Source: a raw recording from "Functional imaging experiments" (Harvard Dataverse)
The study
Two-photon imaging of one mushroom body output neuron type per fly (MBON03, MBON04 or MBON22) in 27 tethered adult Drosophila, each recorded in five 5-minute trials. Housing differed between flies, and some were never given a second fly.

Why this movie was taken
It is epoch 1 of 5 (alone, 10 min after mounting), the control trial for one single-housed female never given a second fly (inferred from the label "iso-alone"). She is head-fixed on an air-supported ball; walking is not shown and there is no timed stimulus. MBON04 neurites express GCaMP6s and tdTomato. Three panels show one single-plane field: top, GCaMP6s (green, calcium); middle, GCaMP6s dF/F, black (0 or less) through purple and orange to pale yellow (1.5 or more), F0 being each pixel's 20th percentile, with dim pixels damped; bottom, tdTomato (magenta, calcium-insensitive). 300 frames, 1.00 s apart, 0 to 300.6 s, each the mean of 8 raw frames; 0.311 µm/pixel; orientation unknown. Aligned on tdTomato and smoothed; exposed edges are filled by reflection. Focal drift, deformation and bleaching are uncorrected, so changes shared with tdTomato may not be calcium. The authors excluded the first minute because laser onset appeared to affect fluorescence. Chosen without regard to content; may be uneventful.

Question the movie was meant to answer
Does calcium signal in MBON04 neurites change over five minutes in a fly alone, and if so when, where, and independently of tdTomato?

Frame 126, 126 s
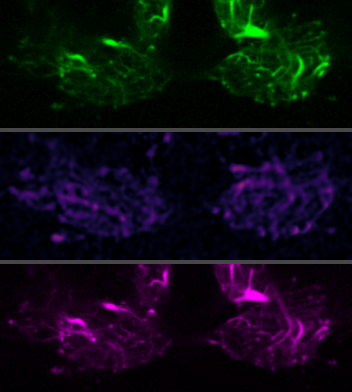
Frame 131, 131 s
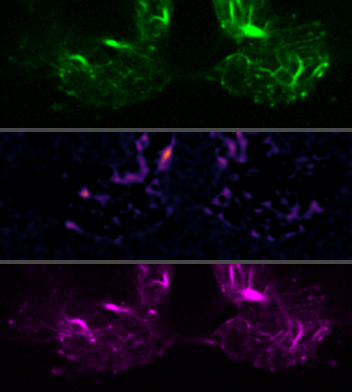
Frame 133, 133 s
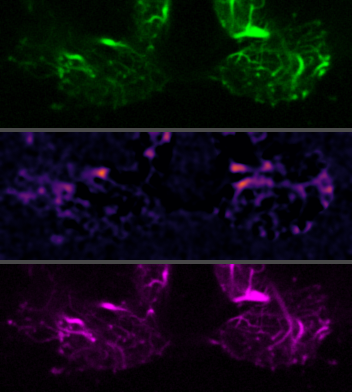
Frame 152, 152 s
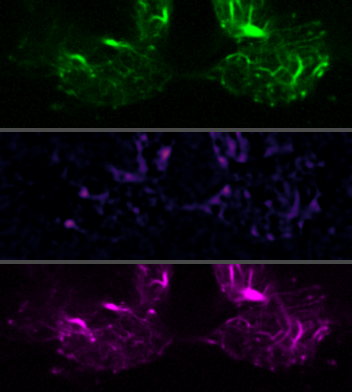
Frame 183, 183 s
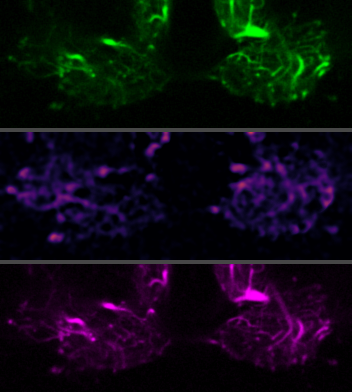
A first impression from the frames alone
Recurring diffuse calcium rises shared by both hemispheres without a timed stimulus. GCaMP6s dF/F fills both fine meshes evenly and then empties, with dark frames between (for example 126 vs 120 s, 267 vs 259 s, 283 vs 277 s). The tdTomato pattern stays nearly the same at 259 vs 267 s and at 279 vs 280 s. The notes measured GCaMP6s steps of about 8-24% against 0-4% in tdTomato. A depth shift should light some branches and darken their neighbours, which these episodes mostly do not do. Inference: spontaneous shared drive to the left and right MBON04, or firing carried by bilateral axons. The background predicts no such activity in a fly that is alone and unstimulated.

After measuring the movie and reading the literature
Fly output neuron signal rises on both sides
In one fly kept alone with no timed stimulus, calcium signal in the fine branches of one memory-circuit output neuron type rose and fell within seconds, usually on both sides of the brain together, while a calcium-blind marker changed much less; what triggers it is untested.

First, what is missing or goes against the claim. The decisive control, a calcium-blind green protein beside tdTomato, does not exist here; nor do behaviour alignment, a volume, or a second fly. Even filling of both meshes with steady tdTomato is also rarer than the first reader implied: of 12 shared peaks after the first minute, 2 meet all criteria in the raw data, 7 rise by more than 4% on both sides, and 9 have green exceeding tdTomato by more than 4% on both sides. Depth wobble explains 37% of raw green variance on each side.

What remains is substantial. Frames 279 to 280 show the best case: within one second green rises 13% left and 9% right over 96-99% of mesh pixels, while tdTomato rises less than 2%. A visible focus shift (131 to 133) instead changes both colours in one mixed pattern. After depth correction from the opposite side, green varies by 5% against a tdTomato floor of 1.1-1.2%, with a left-right correlation of 0.72; tdTomato's own 0.44 shows some motion remains. Events detected on the left alone also rise on the right in 11 of 17 cases, and right-detected events on the left in 10 of 12, against about 20% by chance. Over all five movies of this fly, 82 of 94 left-detected events are shared. Averaging, smoothing and alignment treat both colours alike and should not create the excess.

MBON04 is one glutamatergic cell per hemisphere with sparse dendrites and dense bilateral axons (PMC4273437). Its activity would be expected on both sides, and the strand crossing the midline follows the shared signal. The simplest reading is spontaneous MBON04 activity carried by bilateral axons. Common drive to both cells, for example with walking, is not separable here (PMC10168698 shows walking-related activity in glutamatergic neurons). Trigger, mechanism and the axonal identity of the mesh are inferences.

The sides are not identical: their difference is reproducible (0.95) and a few steady-tdTomato steps are one-sided. Medial upper neurites respond weakly, staying within 4% at 11 of 12 peaks. The activity is not clearly rhythmic and does not begin at 124 s.

The surprise is therefore limited. The nearest paper opened, PMC11525173, already shows spontaneous spiking in six other output neuron types, and anatomy predicts the sharing. What is left as new is the same kind of activity in MBON04 of one fly. The source paper could not be found and may analyse it.

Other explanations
1. Common upstream drive to the two sister cells (walking or arousal, dopamine, Kenyon cells). For: walking raises activity broadly, including in glutamatergic neurons (PMC10168698). Nothing here separates it from bilateral axons; needs 8 Hz or faster data, single-cell labels and ball motion. About 30% as main cause of synchrony; both may act.

2. Focus or motion. For: depth wobble is strong (PC1 34% of tdTomato pattern variance), explains 37% of raw G variance on each side, residual R still correlates across sides (0.44), and only 2 of 12 peaks are clean uncorrected. Against: residual G is about 4 times the R floor, nearly all mesh pixels have the same sign, and a known focus shift looks different. About 8% as the whole explanation.

3. Laser, ambient light or detector gain. Against: in the four named steps medial upper neurites change -2.5 to +3.3% and dark tissue barely changes. About 2%.

4. Non-calcium GCaMP effects (pH, metabolism). No GFP control; the 1 s step f279->280 argues against slow changes. About 8%.

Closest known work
Nearest: PMC11525173 (passages opened): voltage imaging shows variable spontaneous spiking and bursting in six MBON types. Same: MBONs fire without a stimulus. Different: not MBON04; no left-right comparison in passages read. Left as new: the pattern in MBON04, bilateral and unstimulated.

PMC4273437 (passages opened): MBON04 anatomy; dense bilateral axons predict sharing. No activity in passages read.

PMC10168698 (passages opened): walking raises activity across the brain, including glutamatergic neurons, with mirrored left/right components. Not MBON04.

PMC4637407 (passages opened): MBON-gamma5beta'2a/beta'2mp/beta'2mp_bilateral as wake-promoting, activated by dopamine neurons. Evoked.

PMC12889419 (passages opened): left-right coupling in larval mushroom body, odour-evoked.

PMC4416108 (opened): M4/6 odour responses; only a baseline-method passage matched.

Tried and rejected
Not runnable: GFP plus tdTomato control; depth-matched volume; alignment to ball motion; sub-second lead-lag (only 8-frame means); other flies.

Came out against the original claim: even filling with steady tdTomato in only 2 of 12 peaks; onset at 124 s not supported; not fully shared.

Rhythmicity: no dominant period; 48 s and 16 s hold 12% and 10% of power, and 16 s also holds 11% of tdTomato power; peak intervals CV about 0.5.

Pure depth shift: rejected as the whole cause, accepted as a partial cause.

Processing: 8-frame averaging and spatial smoothing act on both colours alike and could shorten or blur events but not raise G over R. The per-pixel F0 dF/F panel exaggerates depth changes, so I used the fluorescence panels. Detrending (20 s) is covered by the shift null. Display gamma was inverted and saturated pixels excluded.

A check's 'upper' region included lateral mesh, so its ratio correlation with mesh (0.89) is not used as evidence about upper neurites.

